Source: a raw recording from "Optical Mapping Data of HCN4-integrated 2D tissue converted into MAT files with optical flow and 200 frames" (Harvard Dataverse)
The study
A collection of 25 high-speed optical mapping recordings of cultured 2D cardiac tissue described as HCN4-integrated (HCN4 is a pacemaker channel). The project README lists neonatal rat ventricular cardiomyocytes, calcium imaging and a 3 x 3 pixel spatial filter; cell type and calcium imaging are inferred to apply here. The authors also computed optical flow, not shown.

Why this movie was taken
It is one recording of the collection, not chosen for its content, and may be uneventful. Code 3 is undocumented (inferred: dish or camera position); movies sharing a code are mostly repeats of one tissue. Single grey panel of the normalised signal: brighter means higher intracellular calcium (inferred). Grey shows change over time, not anatomy or single cells; dark grey can be resting tissue or no tissue. Baseline was removed, apparently by a temporal high-pass filter, so any dip below baseline after brightening, and its slow recovery, can be artefact. 300 frames, each the mean of 2 stored frames (201-800 of 4000); 164 x 164 px enlarged 2x; fixed contrast -0.4 to 1.0. Frame rate, pixel size, indicator, HCN4 cell locations and any pacing or drug are unknown.

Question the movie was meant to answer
How, if at all, does the calcium signal change across the tissue over time, and where?

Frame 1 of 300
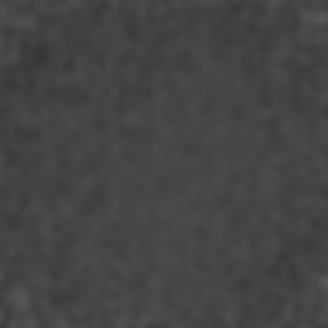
The tissue is probably a confluent sheet of neonatal rat ventricular cardiomyocytes, coupled by gap junctions so that excitation in one cell can recruit its neighbours. In such cells, an action potential opens L-type calcium channels, the entering calcium triggers ryanodine receptors to release far more from the sarcoplasmic reticulum, and SERCA and the sodium-calcium exchanger then clear it. Each beat is therefore a calcium transient, and a propagating beat appears as a moving front of raised calcium. HCN4 carries the inward "funny" current that drives diastolic depolarisation, so cells expressing it could act as a pacemaker if they supply enough current to bring the surrounding sheet to threshold. The recording can show whether calcium rises, where it rises first and how it spreads, although it cannot by itself tie an origin to HCN4, since those cells are not mapped and pacing is unknown.

At this moment the sheet shows no transient: the signal sits close to baseline everywhere, with no front and no focus, and the faint mottling, slightly coarser toward the margins, is most likely noise. The simplest reading is diastole, with cytosolic calcium low between beats, but a single frame cannot distinguish resting tissue from tissue that is silent or absent.

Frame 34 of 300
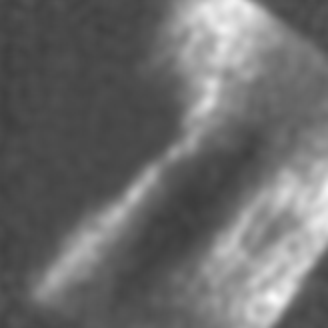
The sheet was in diastole, as suspected, and now fires one propagating beat from a focus inside the tissue. Calcium first rises in a small oblique patch right of and below centre around frames 16-17. By frame 23 it has become an elongated ring, roughly three times longer than wide, whose ends reach the lower edge of the view by frame 26 and the upper-right border by about 29. The wave thus runs fast along one diagonal and slowly across it, as in other aligned cardiomyocyte cultures (PMC4942673), probably because end-to-end coupling carries current across fewer cell junctions per distance; alignment is inferred here.

From both ends the wave then turns into the lower right. By frame 34 active cells along the border, the lower edge and the slow flank enclose a shrinking dark island that has yet to fire, while the opposite flank creeps toward the resting upper left. The two right-hand corners stay dark beyond straight borders, probably the tissue edge.

Cells at the focus give the weakest transient, about a fifth of that in the outer tissue, and the fronts are slowest there. Sparse or weakly responding cells, weak coupling or the normalisation could contribute. HCN4 automaticity could explain the focus, but so could ordinary ectopic firing or a point stimulus.

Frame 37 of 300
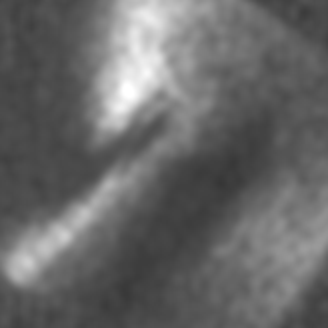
The outward beat is ending on one side while its upper-left limb splits into a fast part and a slow part. Near the top, newly excited cells raise calcium in a bright tongue that runs down-left along the inferred fibre axis, its tip covering several times the distance gained by the lower-left band, which creeps sideways. This supports the anisotropy proposed earlier. Between them lies a narrowing wedge of still-dark tissue, with faint signal entering from its closed end. These cells are probably not yet excited, though locally weak coupling or residual refractoriness could also delay them. The front is dimmest and slowest at the waist beside the wedge, where few active cells may be supplying current to many resting ones; that is a guess.

On the lower right, the last dark island fills by frame 35 as the fronts around it meet, and calcium there then fades without a returning front. Colliding waves end this way because each runs into cells the other has just left refractory, and the straight border leaves no excitable tissue beyond.

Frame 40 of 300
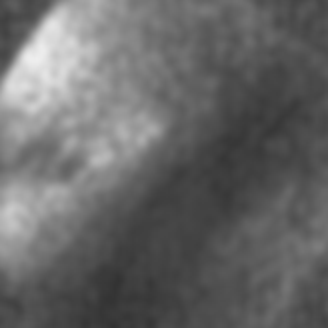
The beat now recruits most of the remaining upper-left tissue, and its fast and slow limbs merge. Calcium spreads from the tongue into the cells beside it as a diffuse rise, then peaks along a sharp oblique border, beyond which the corner stays dark. That border is probably another edge of the sheet. The strong border signal may simply mark the cells excited last, although cells at a sealed edge also have no downstream neighbours to load them.

The wedge fills from its closed end outward as both limbs advance into it, leaving a shrinking, dimmer pocket near the left margin. Its cells were therefore mostly excitable and merely late, which argues against lasting block or refractoriness. In the outer tissue the wave runs obliquely to the inferred fibre axis about as fast as the tongue ran along it, and several times faster than it crossed the axis near the focus, so one uniform fast-slow anisotropy is too simple. Local fibre direction or coupling probably varies. Entry from tissue above the view is unlikely, because cells at its upper edge fire slightly after those just inside.

Behind the fronts, calcium keeps falling on the lower right, with no re-excitation visible.

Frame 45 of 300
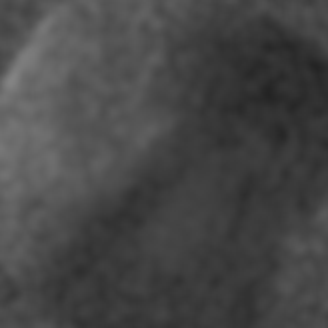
The beat finishes recruiting the sheet and relaxation takes over. Cells at the upper-left border reach their calcium peak around frame 41, and the dark pocket fills at about the same time, though more weakly, so its cells were late rather than blocked. Calcium then falls steeply until about frame 43 and more slowly afterward, leaving a faint rim at the border where cells fired last. Recovery thus broadly follows activation order, as expected if each cell starts its own SERCA and exchanger clearance after firing. The filter may shorten this decay, so it gives no reliable clearance rate.

No front returns from the border or the former wedge. The late pocket did not seed visible re-entry, probably because its neighbours were still refractory. In the upper right, tissue now looks darker than the corner beyond its border. That supports the corner being outside the sheet, but the dip is probably filter undershoot rather than calcium below its diastolic level.

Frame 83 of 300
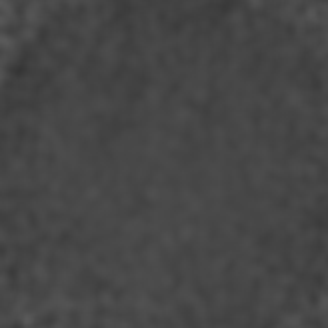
The sheet completes its recovery and returns to diastole, with calcium back at baseline and no second beat visible. Calcium in the last-activated upper-left tissue has mostly fallen by frame 51, leaving only a faint remnant at the border, which then dips below baseline by frame 58. The dip is probably filter undershoot, but its timing still carries information: the elongated area around the focus levels out first, while the borders stay low until about frames 64-70. Recovery therefore keeps the order and oblique shape of activation. The corners escape the dip, including probably the lower left, strengthening the case that they lie outside the sheet.

By frames 77-83 the signal is nearly uniform, with no visible aftertransient or re-entry. The cells have probably regained excitability, but nothing here tests that. HCN4 current could be depolarising pacemaker cells towards the next beat, but calcium imaging would not show this subthreshold phase directly.

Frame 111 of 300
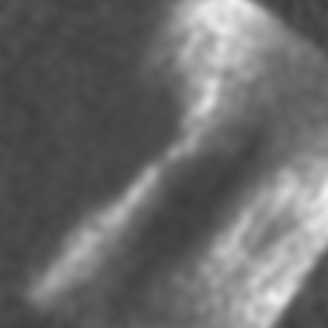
The sheet fires a second beat from apparently the same focus, showing that its cells had regained excitability. Calcium rises there by frames 93-94 after a quiet interval, about 77 frames after the first onset, and is again weakest at the focus. A recurring focus favours a fixed pacemaker or point stimulus over chance ectopy, and the preceding silence argues against continuing re-entry. One interval cannot establish a rhythm or separate HCN4 automaticity from pacing.

The beat again elongates along the inferred fibre axis, reaching the lower edge of the view and then, by frame 106, the upper-right border. The lower right is once more excited from several sides: cells along the border, the lower edge and the slow flank fire first, and by frame 111 oblique streaks of active cells, probably aligned strands, surround a small dark island. The upper-left front advances less. Its thin waist recurs, suggesting slow local conduction set by tissue structure. The front lags inward there, so neighbouring active cells should help rather than dilute current, which weakens my earlier source-sink guess and makes weak lateral coupling more likely. Cells around the focus have already returned near baseline.

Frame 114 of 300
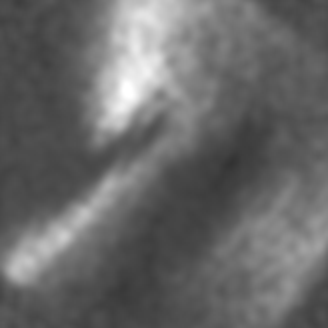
The second beat repeats the first beat's split. From the upper tissue, cells in a tongue raise calcium in sequence down-left along the inferred fibre axis by frame 112, and the tongue then lengthens and brightens through frame 114. Its tip gains several times the distance of the lower-left band, which creeps sideways to the left margin. A dark wedge again separates them. Because this pattern returns after a long quiet interval, residual refractoriness is an unlikely cause; fixed differences in fibre direction, coupling or cell density probably steer the wave.

Calcium is just starting to rise at the wedge's closed end, in faint streaks parallel to that axis, so its cells are again being recruited late. The tongue's stronger signal may mean that many cells there fire almost together, whereas slow lateral spread staggers the band; this is a guess. The upper tissue also advances quickly sideways, but its cells at the upper edge of the view do not fire ahead of those just inside, so entry from outside there is unlikely. On the lower right, the last dark island has filled and calcium falls with no returning front.

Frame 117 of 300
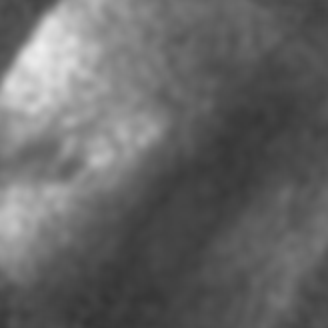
The second beat now recruits almost all of the remaining upper-left tissue. The tongue's tip gains little ground after frame 115, while calcium rises diffusely across the tissue beside it and reaches the oblique border by frame 116. Cells along that border are the strongest by frame 117, as in the first beat. Here the wave runs obliquely to the inferred fibre axis, about as fast as the tongue ran along it, which again argues for locally different fibre direction, or for outer tissue that is better coupled and less anisotropic than the tissue around the focus. The broad, weak rise at frame 116 could mean near-simultaneous firing, but averaging two stored frames would also smear a fast front.

The tongue and lower-left band join at the wedge's closed end, leaving only a small, partly split dark pocket near the left margin. Repeated late filling there favours a stable feature, probably weak coupling or sparse cells, though the pocket is not yet fully recruited. Behind the fronts, calcium continues to fall, with no re-excitation.

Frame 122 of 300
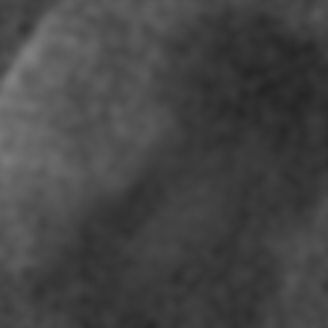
The second beat completes its sweep and the sheet relaxes, repeating the first beat's ending. Cells at the upper-left border reach peak calcium at frame 118, about 77 frames after their first peak. That is close to the interval between onsets, so conduction across the sheet took roughly as long both times.

The pocket is excitable again: its cells raise calcium at frame 118 in oblique streaks along the inferred fibre axis, and by frame 119 the gap has closed. Late but successful filling in both beats supports a stable local delay, perhaps strands with weak side-to-side coupling, rather than block.

Calcium then falls steeply through frame 120 and more slowly to frame 122, lingering at the border and around the former pocket, where cells fired last. The focus is already levelling out while a darker band, probably filter undershoot, follows the wave outward. No front returns, so the late pocket again fails to start visible re-entry.

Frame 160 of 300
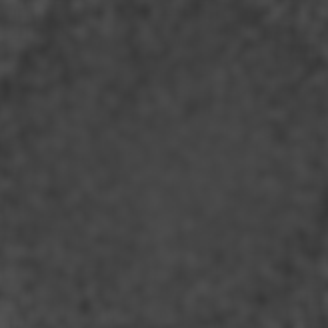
The sheet relaxes from its second beat and settles back into diastole, with no third beat yet. Calcium in the last-activated cells along the upper-left border is down to a faint remnant by frame 128 and the signal there is below baseline by frame 135, probably filter undershoot. The elongated area around the focus levels out first and the borders last, with most of their dip gone by about frame 147. Each stage comes roughly 77 frames after its counterpart in the first beat, so recovery as well as conduction repeats closely, with no sign at this resolution that calcium clearance slows or leaves a growing residue.

The former pocket shows no lingering calcium, so its cells seem to differ in when they fire rather than in whether they recover.

By frames 154-160 the signal is nearly uniform, with no aftertransient and no early rise at the focus. If the source is regular, the next beat should begin there at about frames 170-171; its timing would test for rhythm, but would not separate HCN4 automaticity from pacing.

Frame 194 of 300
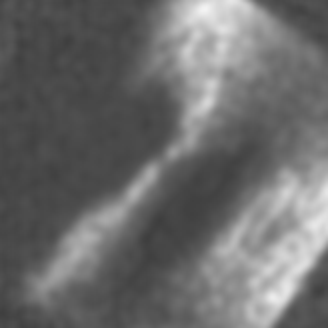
The sheet fires a third beat from the same focus, and its timing suggests the source is not strictly regular. Cells there are still quiet at frame 171, when an exact repeat of the first interval would have fired them, and calcium first rises at about frames 175-176. The ring at frame 183, and now the two opposed fronts with the tongue just emerging, match stages about 160 frames after the first beat and 83 after the second. The intervals are thus roughly 77 then 83 frames. Spontaneously active ventricular cultures vary in this way (PMC9541716), so the variation fits a spontaneous pacemaker better than strictly fixed-rate pacing, but it does not identify HCN4 cells, and two intervals are few.

Conduction repeats the earlier route: calcium runs along the inferred fibre axis to both ends, then enters the lower right from the border and the lower edge while the slow flank fills in behind. By frame 194 oblique active strands surround a small dark island, so much of that tissue is excited from the ends of the axis rather than sideways from the focus. The upper-left waist lags again. The longer interval therefore probably arises at the source, not from slower conduction.

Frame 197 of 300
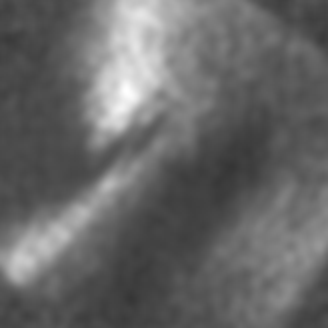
The third beat enters its split phase on schedule: calcium in the upper tissue runs down-left along the inferred fibre axis as a tongue while the lower-left band creeps sideways to the left margin. The tongue's tip jumps furthest by frame 195 and then slows, as its cells brighten and begin recruiting tissue beside them. This stage came at frames 37 and 114, so the 83-frame spacing matches the delay at the focus. Conduction time is therefore nearly unchanged, and the longer interval arose before the wave spread.

The wedge fills in strands. A faint streak appears near its closed end at frame 196, and by 197 it divides the dark tissue into two narrow lanes parallel to the fibre axis. Cells along one strand have probably fired before neighbours just beside them, which supports weak side-to-side coupling over uniformly sparse cells, although staggered entry from both limbs could look similar. At the lower right, calcium falls without a returning front.

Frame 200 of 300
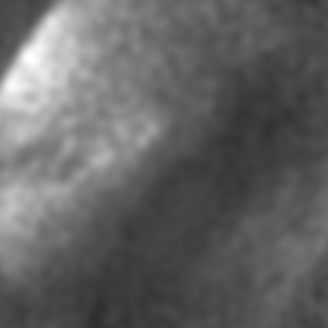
The third beat sweeps across the remaining upper-left tissue, repeating the earlier route. The tongue's tip gains little, while calcium rises diffusely in the cells beside it at frame 198, reaches the oblique border by 199 and is strongest there at 200. This stage follows its counterparts by 160 and 83 frames, so even the late part of the route keeps its timing despite the longer interval. A route this reproducible is probably set by tissue structure. Cells at the upper edge of the view again fire no earlier than those just inside, so nothing suggests excitation entering from beyond it.

The two lanes in the wedge fill from the closed end. In the late pocket near the left margin, several brighter streaks now alternate with darker ones along the inferred fibre axis. Two merging fronts alone would hardly produce so many, so this favours strands with weak side-to-side coupling, although noise may contribute. Cells in the tongue have already lost much of their peak signal, and no tissue behind the fronts re-excites.

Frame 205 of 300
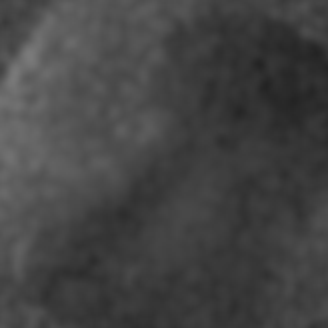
The third beat completes its sweep and the sheet relaxes, with the last excitation converging on the left margin. Calcium along the upper-left border is strongest at frames 200-201, 83 frames after its second-beat peak. The upper stretch of the border is already fading at frame 201 while its lower stretch peaks, so the final recruitment probably runs along the edge toward the late pocket as well as into it from the wedge, though the steps are under a frame or so apart.

The pocket's dark lanes largely fill by frame 201 and are gone by 202. Its strands thus differ by only a frame or two in firing time, a small delay that weak side-to-side coupling could produce. A bright patch beside the wedge holds its place from frame 200 to 202, so it is probably fixed local structure rather than noise.

Calcium then falls steeply to frame 203 and more slowly to 205, lingering in the last-fired tissue. The focus levels out first, a probable undershoot band trails the wave, and no front returns.

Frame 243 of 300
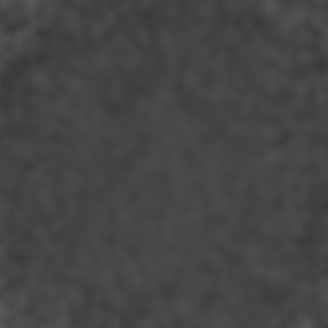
The sheet relaxes from its third beat and returns to diastole, with no fourth beat yet. Cells along the upper-left border keep only a faint calcium remnant at frame 211 and dip below baseline by 218, while the area around the focus levels out first. The dip, probably filter undershoot, has largely gone by about frame 230. These stages match the first two beats, so the 83-frame interval brought no visible change in recovery.

While the dip lasts, all four corners escape it beyond oblique borders. This strengthens the case that the sheet ends at each corner, leaving less room for excitation to enter from outside the view, though tissue could still continue past the sides between them.

By frames 237-243 the signal is nearly uniform, with no aftertransient, so there is no tissue-scale sign of spontaneous calcium release. Small local releases could be averaged out. The focus is quiet, as expected: intervals of 77-83 frames would put its next firing at about frames 252-259.

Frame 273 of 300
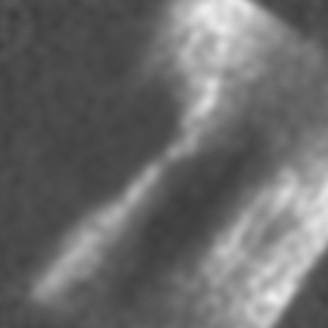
The sheet fires a fourth beat from the same focus, within the predicted window: its cells are quiet at frame 253, stir by about 255 and are clearly active by 258. By frame 273 the beat closely matches the stage seen at frames 34, 111 and 194, giving intervals of roughly 77, 83 and 79 frames. The source thus wavers around 80 frames without steadily speeding up or slowing down, which suits a spontaneous pacemaker, whether HCN4-driven or not, better than fixed-rate pacing.

Along the inferred fibre axis, the active region more than doubles in length by frame 263 and roughly doubles again by 268, reaching the upper-right border, while its sideways growth stays slow. Both calcium signal and front speed rise with distance from the focus, as in every beat, so cells around it probably couple or respond more weakly. In engineered pacemaker tissue, weak coupling helps a small source drive its surroundings (PMC6864514); whether that applies here is a guess.

On the lower right, excitation again arrives from the border, the lower edge and the slow flank. By frame 273 active strands surround a darker strip whose cells have not yet fired. The thin upper-left waist recurs.

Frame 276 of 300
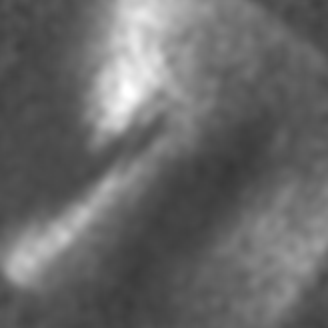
The fourth beat splits again in the upper left as its lower-right limb finishes. The darker strip between active strands at the lower right gains calcium by frame 274, before the whole band fades, so its cells were simply the last ones reached as the surrounding fronts converged. Their meeting leaves no returning wave, as expected when refractory cells lie on every side.

In the upper-left wedge, a faint streak appears near the closed end at frame 275 and leaves two dark lanes by 276, as in the third beat 79 frames earlier. That recurrence makes noise unlikely and suggests fixed aligned strands with weak side-to-side coupling, although staggered entry from both limbs remains possible.

The tongue's tip advances most by frame 274, then slows as its cells brighten and recruit neighbours sideways; the lower-left band creeps to the margin. Conduction therefore keeps its timing, so the interval still appears to be set at the source. No front returns.

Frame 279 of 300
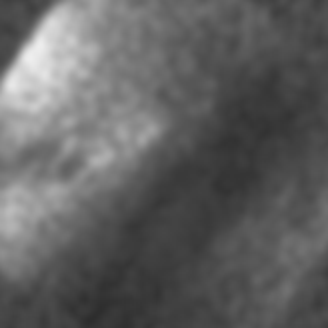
The fourth beat sweeps the remaining upper-left tissue and closes in on the late pocket from several sides. The tongue's tip gains little, while calcium rises diffusely in the cells beside it at frame 277, reaches the oblique border by 278 and is strongest there at 279. This turn comes 79 frames after its third-beat counterpart, so the late route again keeps its timing whatever the interval at the source.

The wedge's two lanes fill from the closed end by about frame 278. By 279 cells near the left margin, on the far side of the pocket, are also active, leaving two dark remnants divided by an oblique streak. Excitation therefore probably enters from the border side too, as I suggested for the third beat, and the pocket's cells fire after most of their surroundings. That fits weak coupling between strands better than mere distance from the source. Behind the fronts calcium falls, with no re-excitation.

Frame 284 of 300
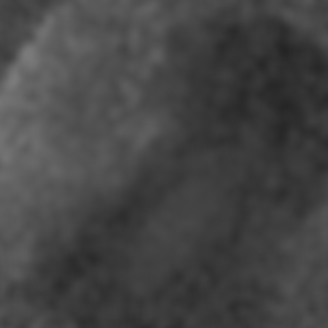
The fourth beat completes its sweep and the sheet relaxes. Calcium along the upper-left border peaks at frame 280, 79 frames after the third beat's peak; between frames 279 and 280 it gains most in the lower stretch of the border, while the upper stretch has already levelled. This supports a last leg of recruitment running along the edge toward the left margin. The pocket's two dark remnants fill by about frame 280, so its cells were late by about a frame, not blocked.

A thin darker seam between the border tissue and the pocket behaves differently: it stays visible through frame 282, while cells on both sides are active, and it lies in the same place in the three earlier beats. A delay alone would have let it catch up, so it is probably fixed local structure, such as sparse or weakly responding cells, and may help slow entry to the pocket.

Calcium then falls steeply to about frame 282 and more slowly to 284, last in the late-fired tissue. The focus levels out inside the probable undershoot band, and no front returns.

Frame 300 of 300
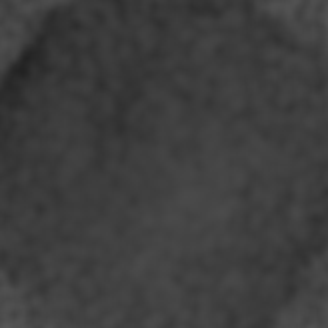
The sheet is still relaxing from its fourth beat when the recording ends. Calcium in the last-fired cells along the upper-left border is a faint remnant until about frame 289, gone by 292. The signal there then dips below baseline, darkest around frame 297 and shallower by 300. The area around the focus levels out first and the corners escape the dip, as before. The dip follows the wave outward and is marked in the tongue's upper tissue and at the upper-left border, where calcium signals had been strong. Undershoot that scales with the preceding transient would do this, supporting a filter artefact.

No aftertransient or returning front appears. The focus is quiet, as expected: the earlier intervals put a fifth beat near frames 333-339, beyond the movie.

Across four beats, the source varied in timing while conduction and recovery repeated closely. That suits a spontaneous focus driving a structurally fixed route, but whether HCN4 cells form the focus, or pacing contributes, remains untested.

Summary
The tissue, probably a coupled sheet of neonatal rat ventricular cardiomyocytes, repeatedly fires from one focus right of and below centre. Excitation passes from cell to cell, and each cell's calcium transient reports its arrival. In cells like these, L-type calcium entry triggers sarcoplasmic reticulum release, then SERCA and sodium-calcium exchange clear the calcium; the movie does not separate these steps.

Four beats reach the same stage at frames 34, 111, 194 and 273, at intervals of 77, 83 and 79 frames. Each spreads fast along one oblique axis, probably fibre alignment, and slowly across it. On the lower right, fronts from the border, lower edge and slow flank close around a last dark island. Toward the upper left, a fast tongue and a slow band enclose a late wedge. The upper-left border peaks at frames 41, 118, 200-201 and 280, about 24 frames after the first calcium rise at the focus. Calcium then falls broadly in activation order. Quiet frames 83, 160 and 243 show diastole; frame 300 still shows probable filter undershoot. No re-entry is visible.

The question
The movie answers this clearly for pattern. Calcium rises at the focus (about frames 16-17, 93-94, 175-176 and 255), travels outward in elongated fronts (34, 111, 194, 273), splits in the upper left (37, 114, 197, 276), and finishes along the upper-left border and in the late pocket (40-42, 117-119, 200-202, 279-281). Between beats the signal is nearly uniform (83, 160, 243).

It answers only partly for mechanism and amount. Absolute conduction speed, beating rate and true decay are unavailable because frame rate, pixel size and unfiltered signal are unknown. HCN4 cells are unmapped and pacing is undocumented, so the source remains unidentified.

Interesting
1. The interval varies by about six frames, while activation times across the sheet repeat to within about a third of a frame, so the variation arises at the focus. I am confident of the timing, but less so of a spontaneous pacemaker, since irregular stimulation could look similar. Spontaneous ventricular cultures vary their rate, but in one such study firing began at the edges and often switched site (PMC9541716), unlike this steady inner focus. Two other recordings with the same position code, perhaps the same tissue, show nearly the same focus and route at intervals near 70 and 77 frames; a third, near 88 frames, starts farther toward the upper right and fires the lower left last. Stimulus records, HCN block with ivabradine and HCN4 staining at the focus would test this.

2. The focus has the weakest calcium signal, about a fifth of the outer tissue's, and fronts speed up severalfold away from it. Weak coupling or weakly responding cells could explain both, and weak coupling can help a small pacemaker drive its surroundings (PMC6864514). Normalisation could distort the size. The pattern is firm, the cause uncertain; voltage mapping and connexin-43 staining would help.

3. The upper-left pocket fires late in every beat, and the wedge fills in separate lanes each time. Weak side-to-side coupling between aligned strands could explain this; confidence is moderate, because sparse cells or staggered entry remain possible. A darker seam at the pocket's border recurs in all four beats and is probably fixed structure. Near the upper-left border the wave runs obliquely to the inferred fibre axis as fast as along it, so fibres may turn or coupling may improve there; the upper edge of the view is not excited early, so entry from beyond it is unlikely. Fibre imaging, nuclear staining and pacing from several sites would separate these.

